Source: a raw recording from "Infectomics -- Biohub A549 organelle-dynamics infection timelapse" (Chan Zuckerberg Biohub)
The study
The archive films live A549 human lung adenocarcinoma cells carrying a fluorescent organelle reporter on Mantis, a combined label-free and light-sheet microscope, either uninfected or infected with Zika or dengue virus. This is one of 12 dengue fields (wells C2, C4) with this marker; there are also 12 uninfected and 6 Zika fields. It was not selected for what it shows and may be uneventful.

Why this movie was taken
To record the G3BP1 reporter and cell appearance over time after dengue virus was added at MOI 5 (well C2). Top: fluorescence, green = G3BP1, a cytosolic protein that gathers in stress granules. A viral sensor (magenta) is listed, but this well shows only background there, so no channel tells which cells are infected. Bottom: label-free phase of the same field, one plane. 22 frames, 27.8 min apart, from 5 h to 14.73 h after infection (taking the archive's hours post perturbation as the first frame); 0.190 µm per pixel. Fluorescence is a projection that may not span the full cell depth, shown at gamma 0.7; bright parts can saturate. Bleaching, drift and focus are uncorrected. Fields of one well can overlap.

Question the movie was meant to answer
Does the distribution or brightness of G3BP1, or the shape and behaviour of the cells, change over these hours, and if so when and in which cells?

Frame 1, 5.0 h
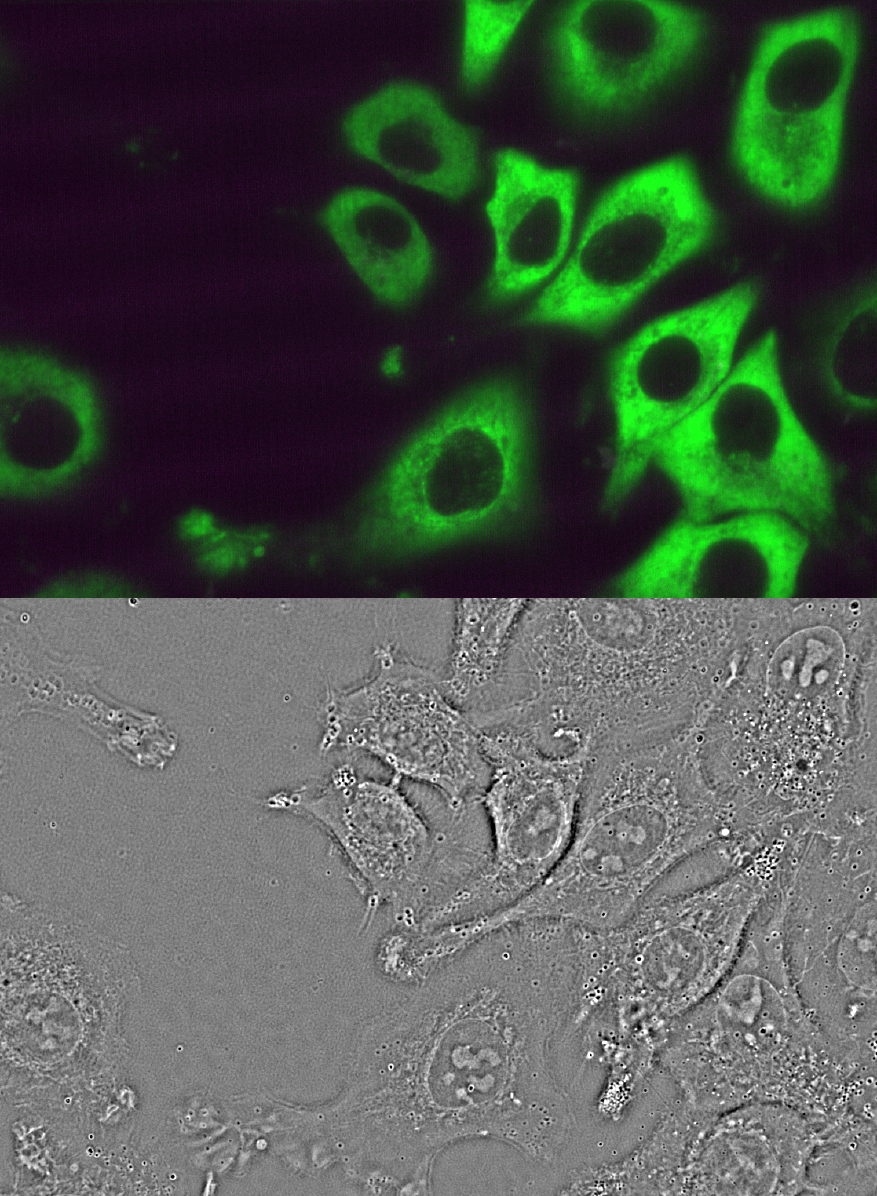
These A549 lung carcinoma cells carry a G3BP1 reporter. G3BP1 is an RNA-binding protein that normally stays dispersed in the cytosol. When stress kinases such as PKR phosphorylate eIF2α, translation stalls, and G3BP1 condenses with the released mRNAs into stress granules. Dengue virus copies its RNA in remodelled ER membranes around the nucleus, and the double-stranded RNA it makes can activate PKR. In other work, however, flaviviruses often suppress granule assembly, and G3BP1 binds dengue RNA, so a diffuse reporter would not rule out infection.

At 5 h the cells look unstressed by this measure. G3BP1 fills the cytoplasm and is largely excluded from the nuclei, with no clear stress granules. Reporter level differs several-fold between neighbours, probably reflecting expression and cell thickness. The large, spread cell at the edge of the open area is the exception in texture: its G3BP1 is mottled and concentrated close to the nucleus. That could be cytosol threading between ER and other organelles in a thin cell, or an early virus-related change; one frame cannot tell. Phase shows adherent cells with intact nuclei, prominent nucleoli, and long processes ending in ruffled or vesicle-rich tips, consistent with motile cells. Which cells are infected is unknown.

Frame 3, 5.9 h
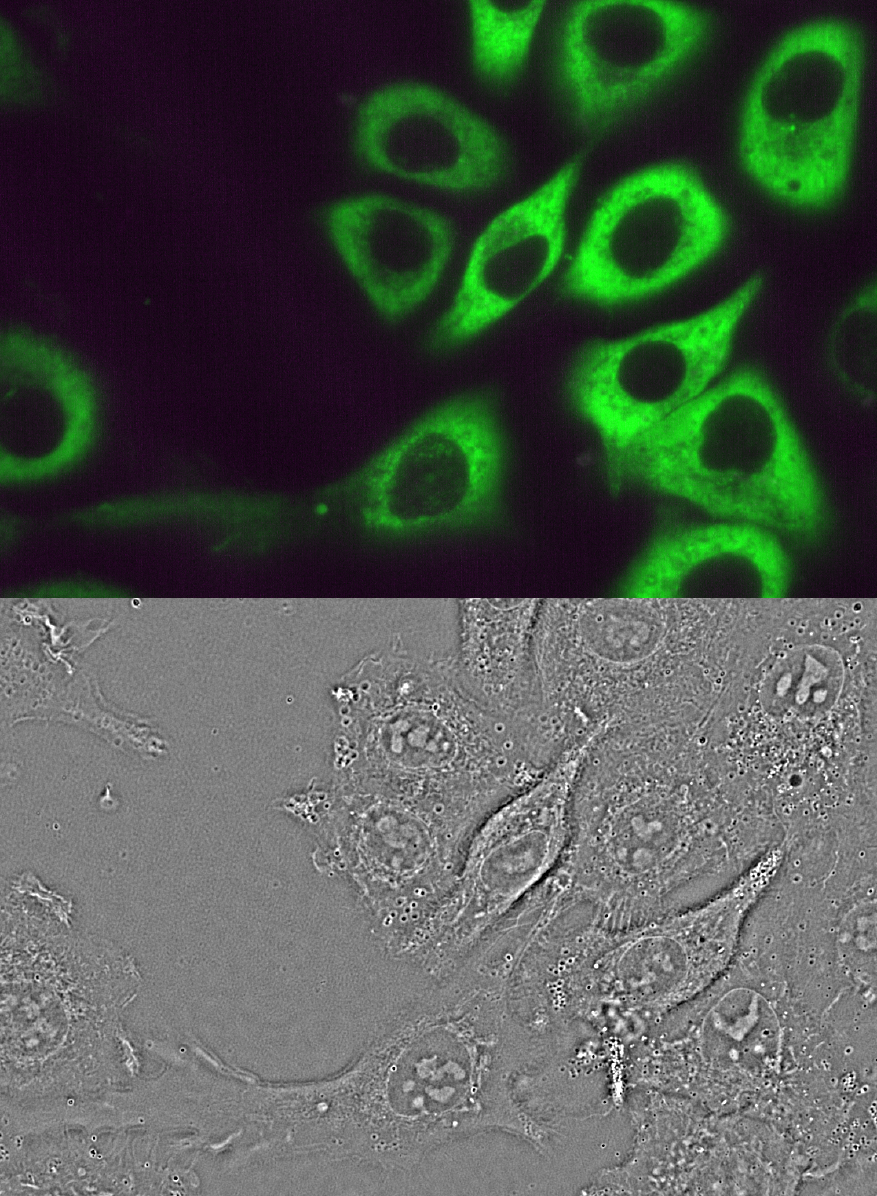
The cells are remodelling their shape and adhesions while G3BP1 stays dispersed, so nothing here indicates a stress-granule response. The cell at the edge of the open area pushes further into it: its ruffled tip gives way to a long, thin extension with a smooth concave margin, and the reporter now faintly fills part of it. This probably reflects actin-driven protrusion and tension between adhesions. The two dim cells beside the gap flatten and spread, while the small brighter cell next to them draws into a spindle. Its larger neighbour withdraws the long process it had sent toward the gap and becomes oval. Such shape changes are ordinary in motile A549 cells and do not identify infected ones.

The edge cell keeps its mottled perinuclear G3BP1, without clear coarsening into granules. Isolated bright spots, one in its extension and one beside the nucleus of the large cell farthest from the gap, are too few to call stress granules.

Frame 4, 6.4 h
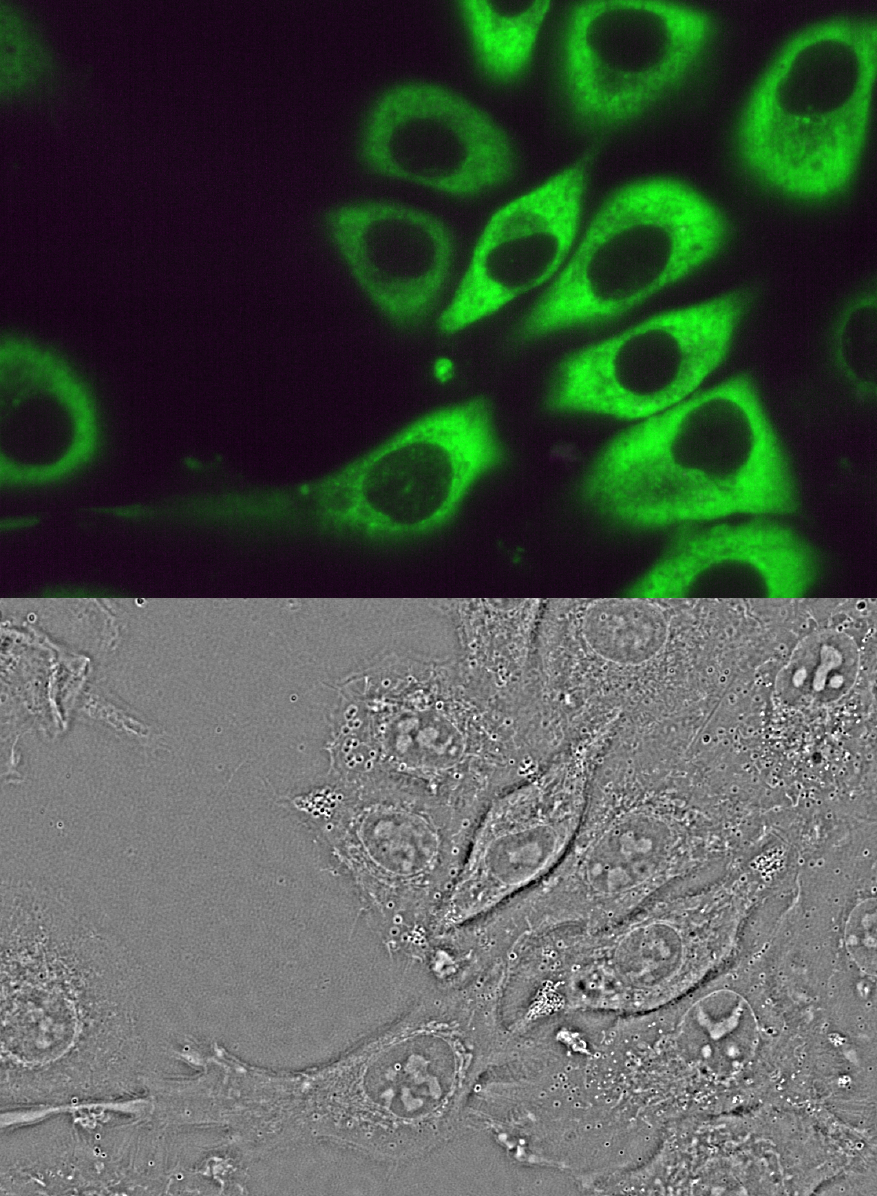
The cells go on rearranging their edges, and G3BP1 remains dispersed, so 6.4 h still brings no stress-granule response. The oval bright cell that had withdrawn its process now extends again toward the gap, becoming teardrop-shaped. The cell beneath it reorganises its vesicle-rich gap-side end into a distinct pointed tip while keeping its process on the opposite side, so it stays stretched between two ends and has not clearly reversed its polarity.

The spindle cell pulls in its gap-side end. Just beyond it sits a new, roughly 3 µm G3BP1-bright body that coincides with a rough, vesicle-rich clump in phase. Because it lies outside the cell body, it is probably a swollen tip or a cytoplasmic fragment left during retraction, rather than a stress granule.

The edge cell keeps its long extension, but cytoplasm has gathered on the opposite side of its nucleus, where G3BP1 is brighter and smoother. Its mottling has not coarsened, which favours changing cell thickness and organelle crowding over progressive condensation, though infection remains untested.

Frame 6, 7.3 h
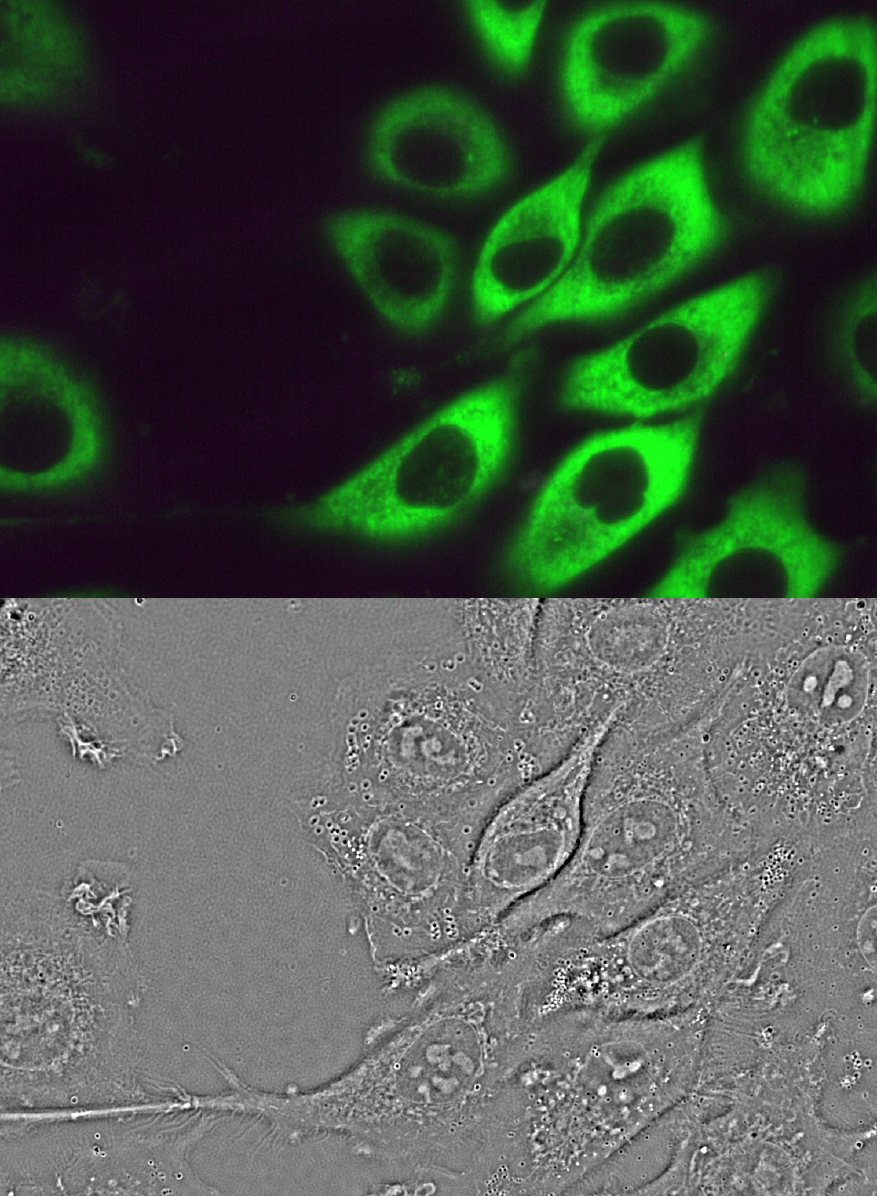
The cells continue to change polarity and shape, and G3BP1 stays dispersed with no sustained granules. The spindle cell finishes withdrawing its gap-side end, leaving a blunt front around its nucleus and a tail behind. Its larger neighbour meanwhile sends a process into the gap with a ruffled tip at 6.9 h that has thinned by 7.3 h. The bright body seen at 6.4 h breaks into faint specks at this tip, so it was more likely cytosol in the neighbour's membrane folds than a fragment of the spindle cell.

The edge cell's extension narrows to a taut strand and loses most of its reporter as its body becomes brighter and more even. Cytoplasm probably drained back into a thickening body, further weakening a virus-related reading of the mottling.

Below, one cell elongates while its nucleus, already slightly dented at 5.0 h, becomes deeply notched, facing vesicle-rich cytoplasm with less G3BP1. Crowded organelles or cytoskeletal forces may indent it. A dent present from the start and deepening as the cell elongates gives no reason to invoke the virus, though infection remains untested.

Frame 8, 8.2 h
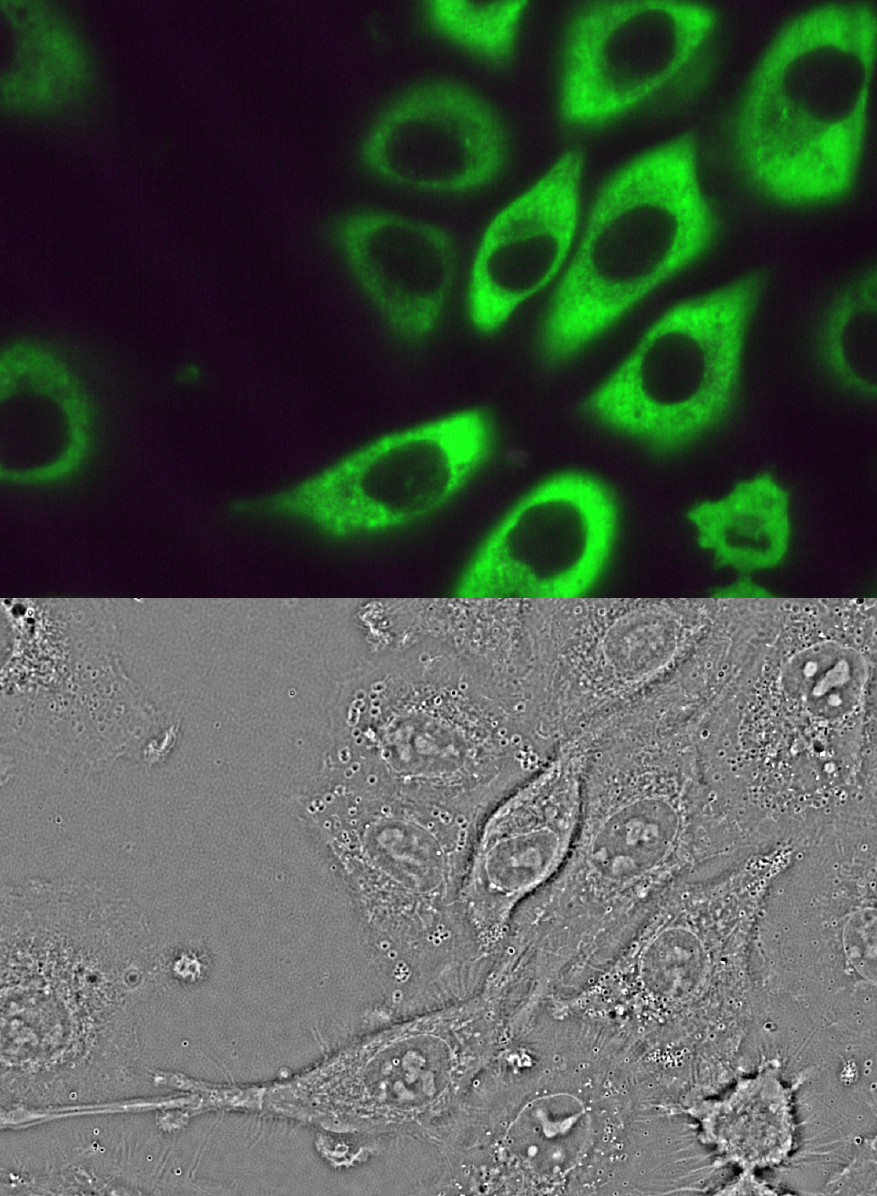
The cell below the group divides while G3BP1 elsewhere stays dispersed. At 7.3 h it is spread, with a nucleus that excludes the reporter. By 7.8 h it has rounded up, and G3BP1 fills its interior except for a faint darker patch, consistent with nuclear envelope breakdown and mixing of cytosol around condensed chromosomes. At 8.2 h a narrow neck joins two lobes, the mark of cytokinesis. In the upper lobe, G3BP1 avoids a compact bar, probably segregated chromatin. The rough cortex and radiating retraction fibres fit a dividing cell still tethered to its substrate. Division shows the cell cycle can proceed here, but does not show that this cell is uninfected.

The notched nucleus rounds out considerably, so its deformation was largely reversible. The spindle cell regrows a gap-side process as its larger neighbour withdraws its own. Reporter also re-enters the base of the edge cell's extension, supporting cytoplasmic redistribution rather than condensation.

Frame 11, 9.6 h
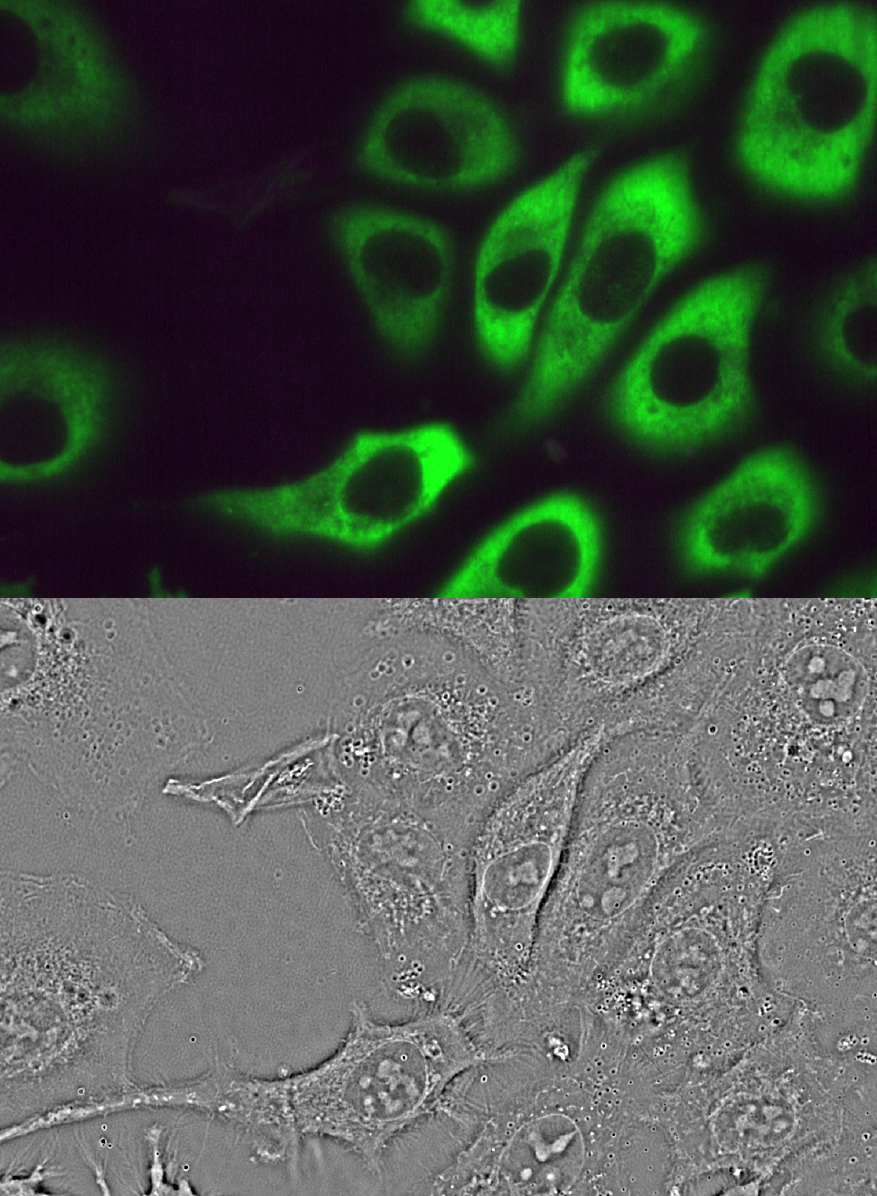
At least one daughter completes mitotic exit, and G3BP1 remains dispersed without stress granules. By 8.7 h the visible upper daughter has flattened and its nucleus again excludes the reporter, so its nuclear envelope probably re-formed within one frame interval. By 9.6 h it is well spread with distinct nucleoli, as expected when ribosomal RNA synthesis resumes. The other daughter lies mostly outside the field, so its fate cannot be judged.

Migration continues. The spindle cell's larger neighbour stretches a G3BP1-containing process toward the edge cell, while the edge cell forms several tethered corners and reporter advances along its extension. Across the gap, a cell spreads a broad lamella with a ruffled corner. Folded sheets with faint G3BP1 come and go beside the dim cells: a narrow one lies between the gap-side dim cell and the edge cell at 9.2 h, and a larger one beside both dim cells at 9.6 h, when the first has gone. Sheets that turn over within one interval are probably ruffled protrusions, though loose fragments are possible.

Round dark spots in some cytoplasm probably mark vesicles excluding G3BP1. None of this identifies infected cells.

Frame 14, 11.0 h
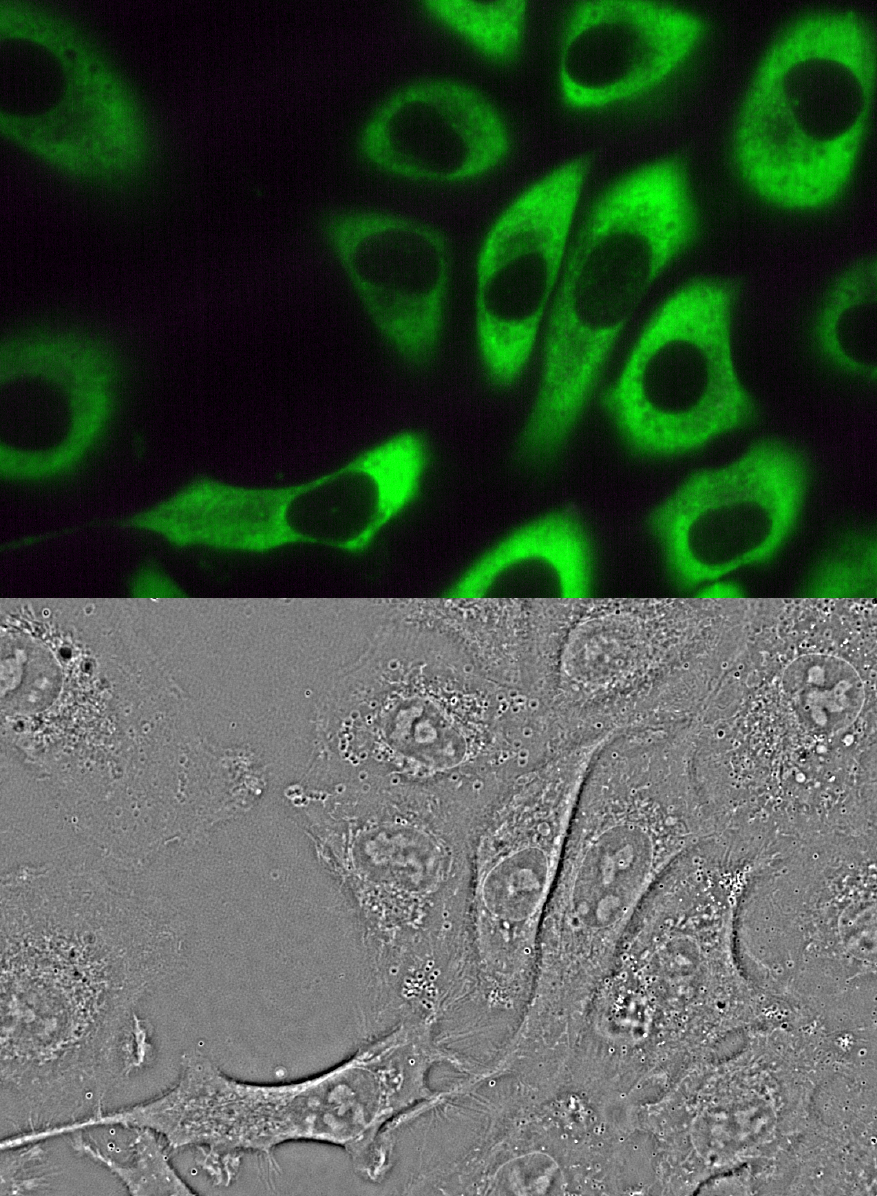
The edge cell now moves its whole body into the gap rather than just extending a process, and G3BP1 stays diffuse. Its nucleus advances steadily, roughly 10 µm since 9.6 h, toward the old extension while nearby nuclei barely shift. Cytoplasm fills the extension's base into a broad, fairly even front, with a thin strand still reaching ahead. The intense reporter behind the nucleus is continuous and smooth, so it is probably thick cytoplasm in a contracting rear. Fine fibres trailing from that rear fit adhesions being left behind. The larger neighbour of the spindle cell keeps a process directed toward this rear.

The cell across the gap from the dim pair also advances, carrying G3BP1 forward behind a thin lamella with a rough tip. The folded sheet beside the dim cells is gone by 10.1 h, which fits a collapsed ruffle, although a detached fragment could have drifted away.

Stress granules remain absent at 11 h. That fits weak or suppressed stress signalling, or uninfected cells, and this movie cannot separate them.

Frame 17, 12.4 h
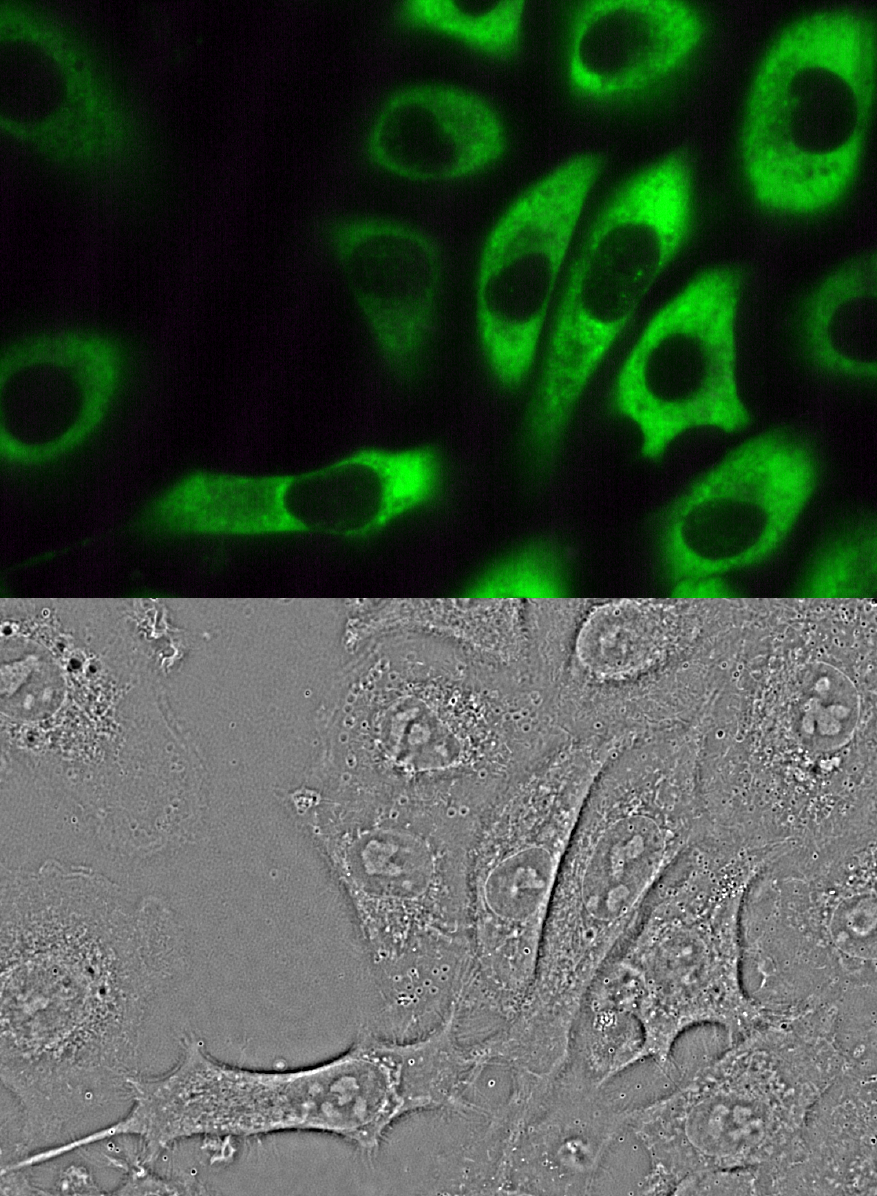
The first sustained change in G3BP1 texture appears in one cell, the spindle cell's larger neighbour. Faint specks over its nucleus at 11.0 h sharpen from 11.5 h, and by 12.4 h a few bright submicron spots lie over or beside the nucleus while the nearby cytoplasm turns grainier. They could be small G3BP1 condensates, but cytosol in nuclear-envelope folds or thin layers over the nucleus could look similar. They are too few and small to call a stress-granule response, and most reporter remains diffuse.

The bright cell beside it retracts its lower border into deep arches between anchored corners, with fibres spanning the concavity in phase. This fits contractile tension against persistent adhesions, and its G3BP1 stays smooth.

The edge cell's advance stalls: its nucleus barely moves and its front becomes blunt, though the leading strand persists. The gap-side dim cell loses signal, possibly through thinning, though bleaching or focus could contribute. Infection status remains unknown.

